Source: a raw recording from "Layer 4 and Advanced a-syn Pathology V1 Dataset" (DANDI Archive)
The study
Alpha-synuclein preformed fibrils, which seed Lewy-like aggregates, were injected into mouse primary visual cortex (V1), and neuronal calcium was imaged there in vivo months later. The collection covers layer 4 (Scnn1a-Cre:GCaMP8s mice, 3-6 months) and a late stage (Thy1-jRGECO1a mice, 11-13 months).

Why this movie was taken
It is one of many runs, a spontaneous activity run from live Thy1-jRGECO1a mouse 1229, 13 months after injection. The file does not say whether this mouse got fibrils or was a control. Two-photon imaging of jRGECO1a, a red calcium indicator in excitatory neurons that brightens when they fire; it does not label aggregates. Left: fluorescence, fixed contrast. Right: rise above baseline in the same field (dF/F against each pixel's 30th percentile in the clip), black 0% to white +49%; fine speckle is noise and embossed edges are tissue motion. The clip is a 59.6 s excerpt (raw frames 690-1289 of 3000, taken at 10 Hz); four raw frames are averaged per frame (0.4 s), with smoothing in time and space, so brief events are blurred. Frames are rigidly aligned (largest shift 9 px); bleaching is uncorrected. Spatial scale and depth are not given. The clip was not chosen for its content and may be uneventful.

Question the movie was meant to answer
What spontaneous calcium activity, if any, do excitatory neurons in this V1 field show, and where and when?

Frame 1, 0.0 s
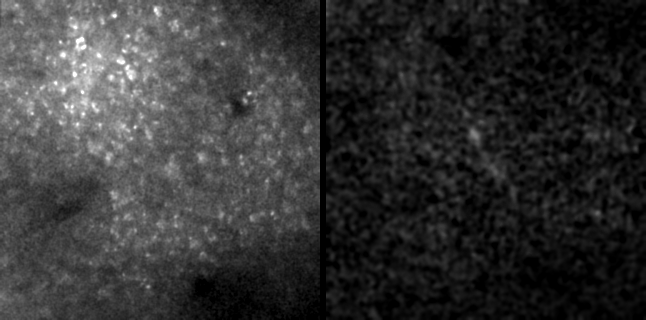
This is the visual cortex of a living, 13-months-post-injection mouse, where excitatory pyramidal neurons carry jRGECO1a. When such a neuron fires, voltage-gated channels admit calcium, the indicator binds it and brightens, then fades over hundreds of milliseconds as pumps and buffers clear the calcium. With no stimulus, activity comes from recurrent cortical circuits, thalamic input and arousal state. Misfolded alpha-synuclein spreading from fibrils could disturb synapses and firing, but this animal's treatment is unknown, so the run can only show what this patch of cortex does by itself.

At the start the network looks mostly quiet: few sites rise clearly above their own baseline. The exception is a faint oblique streak with a brighter spot near the middle of the field, probably calcium in a dendrite or other process crossing the plane, although slight tissue movement along a fixed edge could imitate it. The many compact bright spots in the raw fluorescence are not matching rises, so their brightness reflects resting indicator rather than current firing. Some may be small cell bodies or process cross-sections, others jRGECO1a trapped in lysosomes or age pigment, both known from other work. The dark gaps are probably blood vessels or their shadows, which hold no indicator.

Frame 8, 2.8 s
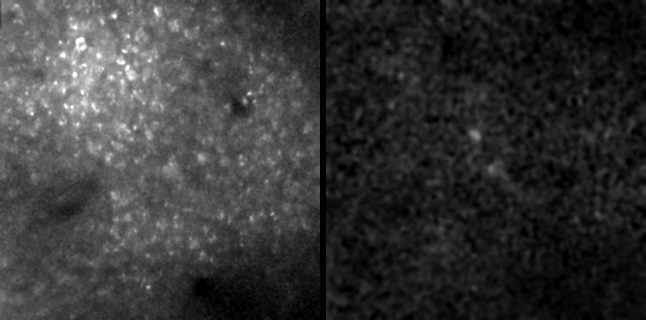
Two small sites near the middle of the field hold raised calcium throughout these 2.8 s, while the surrounding network stays quiet. The upper site stays compact and almost steady. The lower one is broader, changes outline from moment to moment, and overlies a diffuse bright patch in the raw fluorescence that could be a slightly out-of-focus cell body or thick dendrite.

A single spike's jRGECO1a signal would largely fade within about a second, so such persistence suggests repeated firing or slowly cleared calcium. A slow focus shift or bleaching of a bright structure could also hold a site above its clip-wide baseline. The streak between them weakens by 0.4 s, so my single-process reading is now less secure: these could be two neurons, or two parts of one cell with the link out of plane. Paired light and dark flecks elsewhere fit tissue motion, and no coordinated population event appears.

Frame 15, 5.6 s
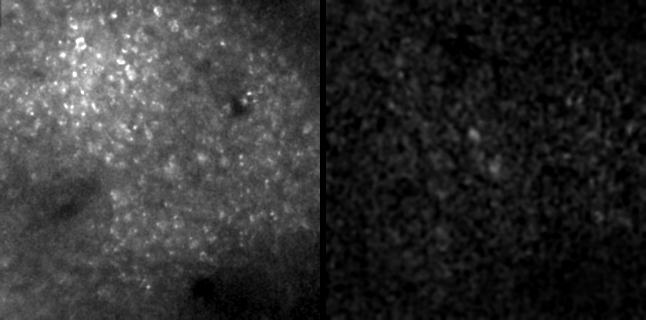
The same two sites stay above baseline, now for 5.6 s, with neither a sharp onset nor a steady decay, and no other cell clearly joins them. One burst of spikes should have faded by now, so if this is calcium, the cells are probably still firing at a low, sustained rate or clearing calcium unusually slowly. Such slow clearance could reflect strained pumps or mitochondria in an ageing or diseased neuron, but nothing here tests that. The lack of any discrete transient makes a slow focus change or bleaching more plausible than before. The sites' small fluctuations do not clearly track each other, so they give no good evidence of shared firing.

The tissue as a whole brightens by about 2%, peaking near 3.6 s while the puncta stay sharp and still, and returns by 5.6 s. A weak synchronous input to axons and dendrites could do this, and so could a change in blood volume or laser power; two-photon signals from activity-independent GFP also change by about 1% with behaviour (PMC12119086). The rise is similar in bright and dim tissue and picks out no cell bodies, so it is no clear population event. Ring-like flecks beside the small dark gap fit tissue motion rather than firing.

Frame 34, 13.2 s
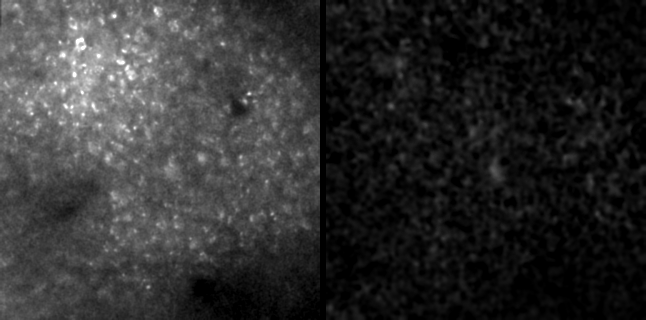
The upper of the two sites starts back towards its own baseline while the lower one stays raised, so their signals now separate. The upper site is still compact at 6.8 s, about 16% above its surroundings, sags only slightly to 9.6 s, then falls by nearly half between 10.0 and 10.8 s and stays near 7% through 13.2 s. If this is calcium, the neuron or dendrite has probably slowed its firing, letting pumps and exchangers remove part of the load. A partial fall that then levels off is slower than jRGECO1a's decay after one brief burst, so firing may have tapered, or clearance may be slow.

This divergence weakens a shared focus change or steady bleaching as the explanation for both sites, and makes one uniformly active cell less likely. Local movement in depth could still affect the upper structure alone.

The lower site's persistence at about 10% to 13.2 s, without a clear transient, remains ambiguous. Other faint spots come and go within noise, and no population event appears: the rest of this patch stays quiet.

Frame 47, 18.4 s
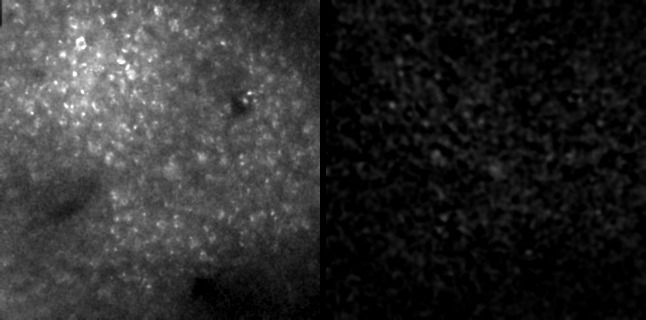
The lower site still holds a weak rise, now for more than 18 s, while the upper one loses the rest of its signal, reaching its baseline by 16.0 s, and the rest of the excitatory network remains quiet. If the upper signal was calcium, its load has now been cleared in two slow stages over about 6 s. The lower signal is clear at 14.0 s, nearly merges with the background at 14.8 s, then returns faintly through 18.4 s. That dip and recovery is close to the noise, so it does not show a pause and restart in firing. If this is calcium, the cell is probably firing sparsely or keeping its resting calcium high. Slow focus drift over the diffuse bright patch beneath it would look much the same, and the absence of any sharp onset still prevents a choice.

A small spot to its left appears at 18.4 s over a structure already bright in raw fluorescence, amid oblique light and dark streaks that indicate tissue movement. It could be a brief calcium rise, but displacement is likelier. Another bright punctum flickers on and off without the fast-rise, slower-decay course of a transient.

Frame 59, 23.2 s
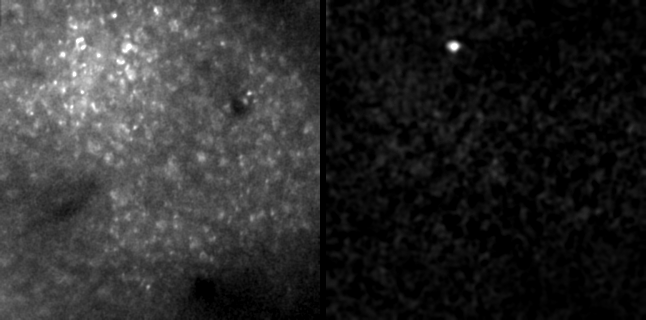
One excitatory neuron, or a compact part of one, brightens abruptly: the first convincing change in this clip, and probably a calcium rise. The site lies between resting puncta in the brightest cluster of the raw field. It is flat to 22.0 s, lifts faintly at 22.4 s, is about 50% brighter by 22.8 s and reaches the top of the scale by 23.2 s. The gap between neighbouring puncta fills in, with no paired dark edge, so sideways displacement is an unlikely cause. The new signal is about half as wide as the ring-shaped cell body beside it, so it may be a thick dendrite or the edge of a soma. A rise this large probably reflects a burst of spikes opening voltage-gated calcium channels; its decay, still to come, will test that. The surrounding puncta change their pattern slightly over the same 0.8 s, a small depth shift that may mark the start of a body movement, so a focus contribution is not excluded. No other cell joins.

The lower central site keeps about a 9–11% rise to 21.6 s, then drops to about half of that by 22.4 s. Such a fall could be weak tonic firing easing or tissue drift. The spot to its left was gone by 19.2 s, as displacement or noise would predict.

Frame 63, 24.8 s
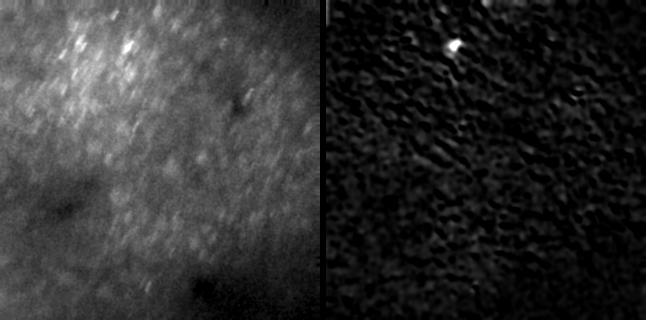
The neuron, or neuronal compartment, that switched on at 22.4–23.2 s keeps its calcium high through 24.8 s and has probably risen further. A single brief burst should already be fading: in other Thy1-jRGECO1a mice the signal halves in 110–180 ms (PMC6181368). It is therefore probably still firing, with new calcium entry at least matching removal by pumps and exchangers, although slow clearance after a large burst could contribute. The core at the display's ceiling is larger than at 23.2 s, but smearing inflates it, so the size of the increase is unsure.

From 23.6 s the tissue itself visibly moves: resting puncta smear along one oblique axis and paired light-dark ridges spread across the field, strongest at 24.8 s. The mouse is probably shifting posture, running or grooming. The site's lopsided outline now belongs to this motion, but it filled in before the smearing began. Calcium entry preceded visible smearing by about a second; one such pairing cannot link them. No other cell clearly joins: a faint spot right of centre fits displacement or noise.

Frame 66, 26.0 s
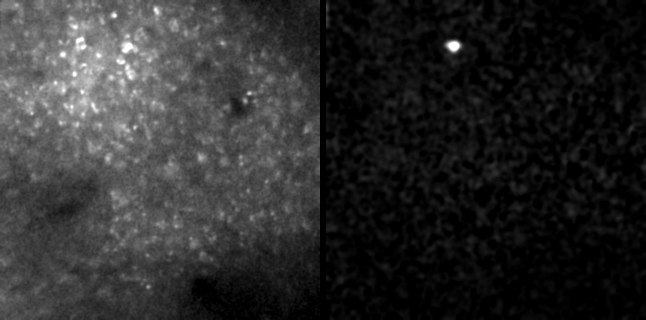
The neuron, or compartment, that switched on at 22.4–23.2 s reaches its highest calcium signal around 26.0 s, more than 3 s after onset. With the tissue sharp again, the unclipped rim of the site is about half as bright again above baseline as it was at 23.2 s, so calcium kept building after the first jump. Repeated firing probably keeps calcium channels opening faster than pumps and exchangers remove the ion; slow clearance after a large burst could help. The display's ceiling hides the true height.

The tissue stays displaced through 25.2 s, then settles between 25.6 and 26.0 s: resting puncta become compact again and the ridges vanish, as if a brief body movement had ended. The neighbours return close to baseline while this one site stays bright and regains a rounded outline, so smearing is a poor explanation for it.

No other cell or patch of neuropil stays raised once the tissue is still. In mouse V1, locomotion raises activity in about 47% of excitatory neurons during visual stimulation but in 28% in darkness (PMC5030095), so a weak response without a stimulus would not be surprising; motion could also have hidden a brief one.

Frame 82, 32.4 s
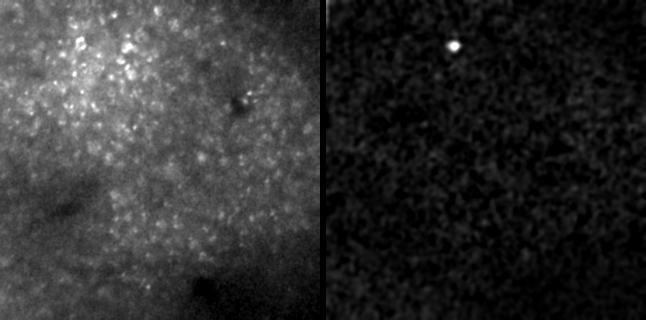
The neuron, or compartment, that switched on at 22.4–23.2 s now loses part of its calcium signal, but remains far above baseline more than 9 s after onset. The rim below the display's ceiling falls from its peak at 26 s to about two thirds of that height by 31.6 s, then begins to recover by 32.4 s; the saturated core shrinks and regrows with it. jRGECO1a would have faded completely after one burst, so firing that slackens and resumes is a natural reading, with calcium removal lagging behind entry. Impaired pumps, exchangers or mitochondria could also slow the fall.

The resting puncta around the site are by 29–31 s almost back to the pattern they had before onset, yet the site stays bright. A lasting shift of the whole tissue in depth therefore cannot hold it up. A single structure that moved independently of its neighbours is still possible.

The lower central site shows a faint, diffuse rise over its bright raw patch at 28.8–31.2 s, then sinks toward noise by 32.4 s. This could be weak renewed activity or focus drift. The rest of the network stays quiet.

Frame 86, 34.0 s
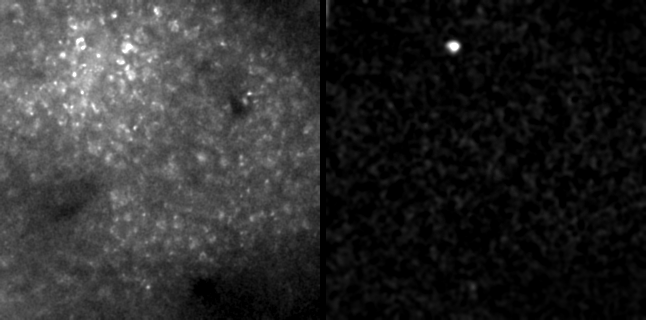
The one active neuron, or compartment, regains much of its calcium signal, reaching about nine tenths of its earlier peak at 33.2 s before easing slightly by 34.0 s, nearly 11 s after onset. The bright core, smallest at 31.6 s, grows back in tissue that stays sharp. If this is calcium, entry has overtaken removal again, as renewed or faster firing would do. The swing is larger than the flicker of resting puncta, which makes an inert bright structure sitting unchanged in the plane harder to accept, though a small independent movement could still modulate it.

The neuropil brightens by about 2% across the field, peaks near 32.8 s and returns by 34.0 s. The puncta stay sharp, so this is not obvious movement. Weak synchronous input to axons and dendrites could do it, but so could a change in blood volume, laser power or depth, and the rise is strongest in percentage terms in dim tissue. No other cell clearly becomes active, so whatever drives the bright site does not visibly recruit its neighbours.

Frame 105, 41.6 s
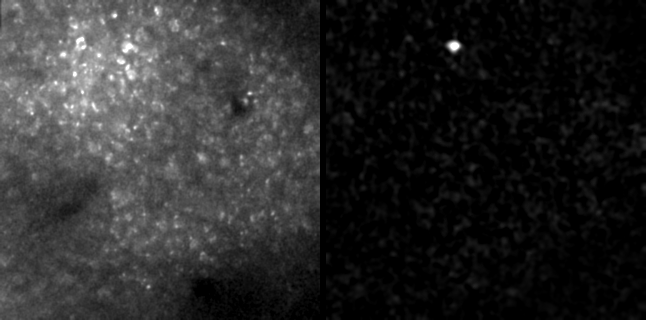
The one active neuron, or compartment, still holds high calcium at 41.6 s, some 19 s after its onset, now fluctuating modestly at about four fifths to nine tenths of its peak with no clear trend. Firing that continues irregularly, or slow calcium removal, could do this; either would be unusual at this duration for a cortical excitatory cell, whose jRGECO1a signal normally falls within a second. A bright structure that moved into the plane on its own remains possible, but the tissue around it drifts back and forth in depth meanwhile without taking the site along.

Near 37.2–37.6 s the surrounding tissue rises faintly and unevenly, mostly toward the left, lower and right parts of the field, then falls back by 39.2 s. Synchronous input to axons and dendrites could produce such a brief neuropil signal, but the puncta lose sharpness and the field's edge shifts at the same moment, so movement is likelier. The site keeps its size through it, although the display ceiling could hide a change. No other neuron clearly joins.

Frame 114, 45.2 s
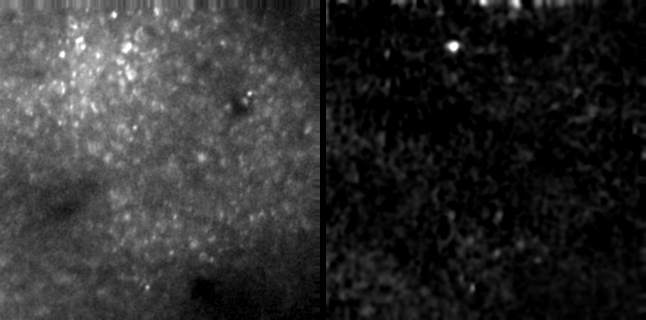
The one active neuron, or compartment, loses about a quarter of its calcium signal between 41.6 and 43.6 s, while the tissue is still quiet and sharp, and regains it by 44.8 s. A fall and return over about 3 s would fit firing that slows and resumes, with pumps removing calcium in between. The recovery, though, coincides with a second body movement, so a changed position could account for it. By 44.8–45.2 s the resting puncta stretch along one axis, differing from the oblique smear at 24.8 s, and edge streaks show the alignment shifting. The mouse is probably running, grooming or adjusting posture.

The tissue around the site now sits at a clearly different depth, yet the site stays compact and near the display's ceiling. That weakens the idea of a structure only just caught in the plane, but a thick one could remain in view.

A faint diffuse rise starts along the lower field at 44.0 s and spreads by 45.2 s. Arousal-related input to neuropil could cause this, but it includes the dim, vessel-shadowed tissue, where a small depth change produces a large percentage rise. Movement is likelier, and no other neuron clearly joins.

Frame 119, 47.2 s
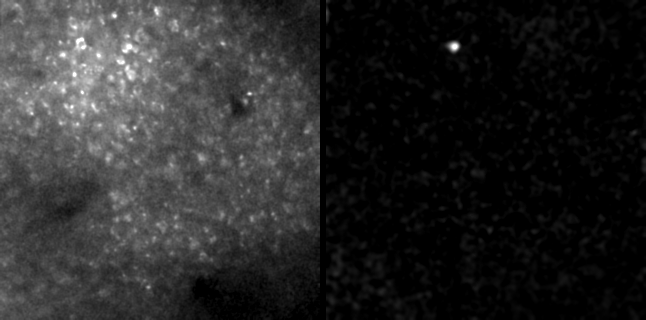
The second movement subsides, and the tissue returns to near rest without leaving any newly active cell. The diffuse rise, greatest in the lower field, peaks around 45.6–46.0 s at 3–4%, then sinks almost to baseline by 47.2 s as the puncta sharpen and the alignment shift disappears. Arousal-driven input to axons and dendrites could fade this fast, but such close tracking of the displacement makes a brief depth change the better explanation.

The one active neuron, or compartment, stays bright through the settling, 24 s after its onset, but its signal drops by about a third from 45.2 to 47.2 s. Its saturated core is smaller, with a dimmer shoulder on one side. Calcium may be falling, but the dips at 31.6 and 43.6 s both recovered, and a slightly different resting position would also reshape it.

In the sharp tissue, some bright neighbours show rings with dark centres. These are probably cell bodies with indicator kept out of the nucleus, and they stay at baseline: living-looking neurons, but quiet.

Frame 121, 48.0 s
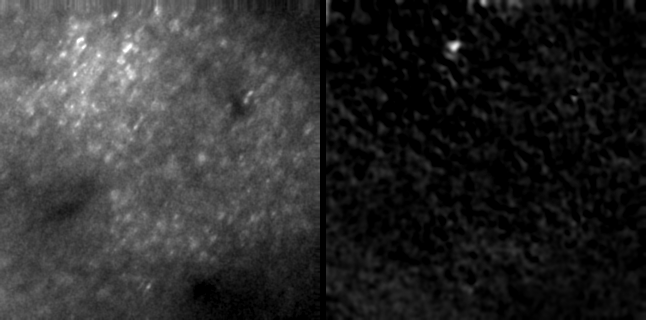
The tissue moves again within a second of settling, so the second movement had probably only paused. The animal may be running or grooming in bouts. The resting puncta begin to lengthen at 47.6 s, and by 48.0 s they smear obliquely, much as at 24.8 s, with light-dark ridges across the field.

The one active neuron, or compartment, still carries a strong signal more than 25 s after onset, but it looks dimmer and lopsided, with a faint tail beneath it. Smearing spreads its light over more tissue, so this is not evidence that calcium is falling, and the drop at 47.2 s cannot be followed up until the tissue is still.

The diffuse rise in the lower field returns faintly from 47.6 s. Arousal-related neuropil input could precede movement like this, but the alignment is already shifting at the upper edge by then, so a depth change remains likelier. No other neuron clearly joins.

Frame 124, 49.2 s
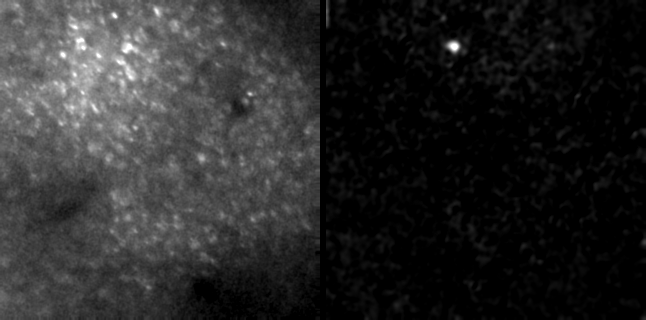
The tissue settles again, and the one active neuron, or compartment, emerges with its calcium signal still high, 26 s after onset. As the resting puncta sharpen from 48.4 to 49.2 s, the site loses its faint tail and regains a compact core near the display's ceiling, back to about its level before this pair of movements peaked. Its dimmer, lopsided look at 48.0 s was therefore largely smearing, and the drop at 47.2 s was another dip that recovered. The surrounding puncta are settling at a depth different from before, yet the site persists, so a whole-tissue focus change does not explain it. That cannot separate sustained firing or failed calcium removal from a bright structure that moved into the plane independently of its neighbours.

The diffuse lower-field rise weakens over the same second, lingering faintly at the lower left at 48.8 s. Decaying neuropil calcium could lag like this, but so could tissue still relaxing in depth, which remains likelier. No other neuron is left active, so this bout, too, brings no visible recruitment.

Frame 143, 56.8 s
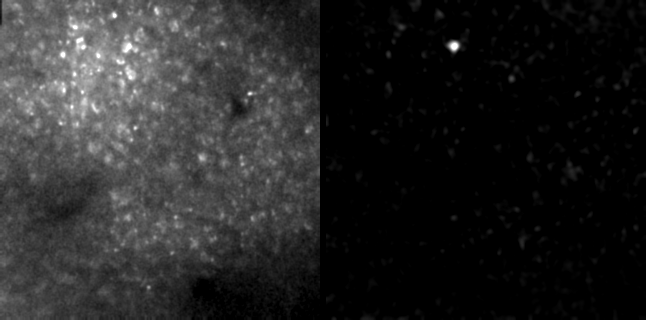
The one active neuron, or compartment, keeps a strong calcium signal through 56.8 s, more than 34 s after onset, but eases downward after about 51.6 s, to roughly 15% less by the end of the interval. The tissue is calm for most of this time, so the signal does not depend on body movement. Steady firing or slow calcium removal would have to hold calcium high for half a minute, which is unusual for a cortical excitatory cell. A bright structure that shifted into the plane on its own is still possible, but the slow easing, after earlier dips and recoveries, fits it no better than calcium.

The faint haze over the upper neuropil at 49.2 s is gone by 50.4 s, and the whole field is then slightly dimmer than before. From about 50.4 s the resting puncta hold a lastingly changed pattern, and several look sharper and sit slightly above baseline, probably because the tissue settled at a different depth rather than because cells fired together. The bright site barely changes with this shift. A faint spot and a diffuse patch to the right, clearest at 56.8 s, barely exceed the flicker, so no second active cell is established.

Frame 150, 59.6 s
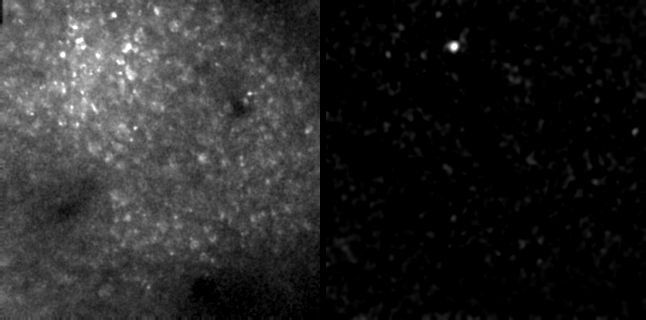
The one active neuron, or compartment, ends the clip with its calcium signal still near the display's ceiling, about 37 s after its onset, and the tissue stays still throughout. The bright core clips the display, but its unclipped rim is now about a third lower than at its height near 26 s, so there has been a slow, uneven and incomplete decline, far slower than the sub-second fading expected after one burst. Bleaching of a few percent across the field is too small to account for it. Prolonged firing with irregular pauses, or a cell that clears calcium poorly, fits this course best; a structure that moved into the plane independently and partly left it again is not excluded.

The diffuse patch to the right weakens by 57.6 s and the spot above it loses its compact shape by 59.6 s, so neither becomes a second active cell. Specks multiply across the field at 59.6 s as the raw fluorescence turns grainier, probably because temporal smoothing has fewer frames at the clip's end, not because neuropil fired.

Over this minute the patch therefore shows one large, long-lasting rise and no clear population event; brief or weak firing could have been missed.

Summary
Excitatory neurons in this V1 patch report firing through jRGECO1a: spikes open voltage-gated channels, entering calcium brightens the indicator, and pumps and exchangers then clear it. For most of the minute the network stays quiet. From 0 s two sites near the middle of the field hold weak rises. The upper, about 15% above its surroundings, falls by nearly half at 10–11 s and reaches baseline by 16 s; the lower holds about 9% to 21.6 s, halves by 22.4 s and returns faintly at 28.8–31.2 s. Between 22.4 and 23.2 s one compact site among the bright puncta jumps from baseline to the display's ceiling. It keeps rising to about 26 s, dips and recovers around 31.6, 43.6 and 47.2 s, and ends at 59.6 s about a third below its peak. One burst cannot explain this; prolonged irregular firing or poor calcium removal fits best, while a structure moving into the plane independently of its neighbours is not excluded. Tissue movement, probably from the animal's behaviour, occurs at 23.6–25.6 s and in bouts from about 44 to 49 s, after which the tissue rests at a different depth. The site survives both, and no neighbours visibly join. The whole field brightens by about 2% near 3.6 and 32.8 s without visible movement; neuropil input, blood volume or laser power could each do this.

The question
The movie answers partly. It shows no clear population event and no neuron with a recognisable brief transient, meaning a fast rise followed by decay within a second or two. The one strong change is the single site that lifts off at 22.4 s, saturates the display by 23.2 s and remains bright to 59.6 s; it is absent at 18.4 s. It rises over seconds, fluctuates and declines slowly, which favours calcium, but whether spontaneous firing drives it is unresolved. A small depth shift coincides with its onset, yet the tissue returns almost to its earlier depth by 29–31 s while the site stays bright. The weak central sites could be low activity or focus drift. Brief or weak firing may be lost to averaging and noise. The unknown treatment means nothing here can be attributed to alpha-synuclein.

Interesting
First, the long-lasting rise at one site. It could mean prolonged firing or a neuron that cannot clear calcium, as a stressed or light-damaged cell might; I am sure of the rise and its slow partial decline, but only moderately that it is calcium. A similar compact rise, lasting to the end of its clip, appears in another mouse of this collection (1127), so it is not peculiar to this field. Unaveraged, unsaturated traces from all 3000 frames would show its full course, and a reference z-stack or a calcium-insensitive label would expose a shift in depth.

Second, the two central sites fade separately. This could reflect low tonic firing winding down in different cells or dendrites. Confidence is low. Neuropil-subtracted traces, corrected for bleaching and compared with neighbouring tissue, would test it.

Third, movement brings no visible recruitment. In mouse V1, locomotion engages about 47% of excitatory neurons during visual stimulation but 28% in darkness (PMC5030095), so a weak response without a stimulus may be normal, or motion and averaging may hide it. In another study, mice seeded with fibrils in the striatum showed increased spontaneous and whisking-related activity in somatosensory cortex (PMC8643497). Confidence is low. Treadmill and pupil recordings across many bouts, in fibril-injected and control mice, with later staining for phosphorylated alpha-synuclein, would show whether responses differ with pathology.

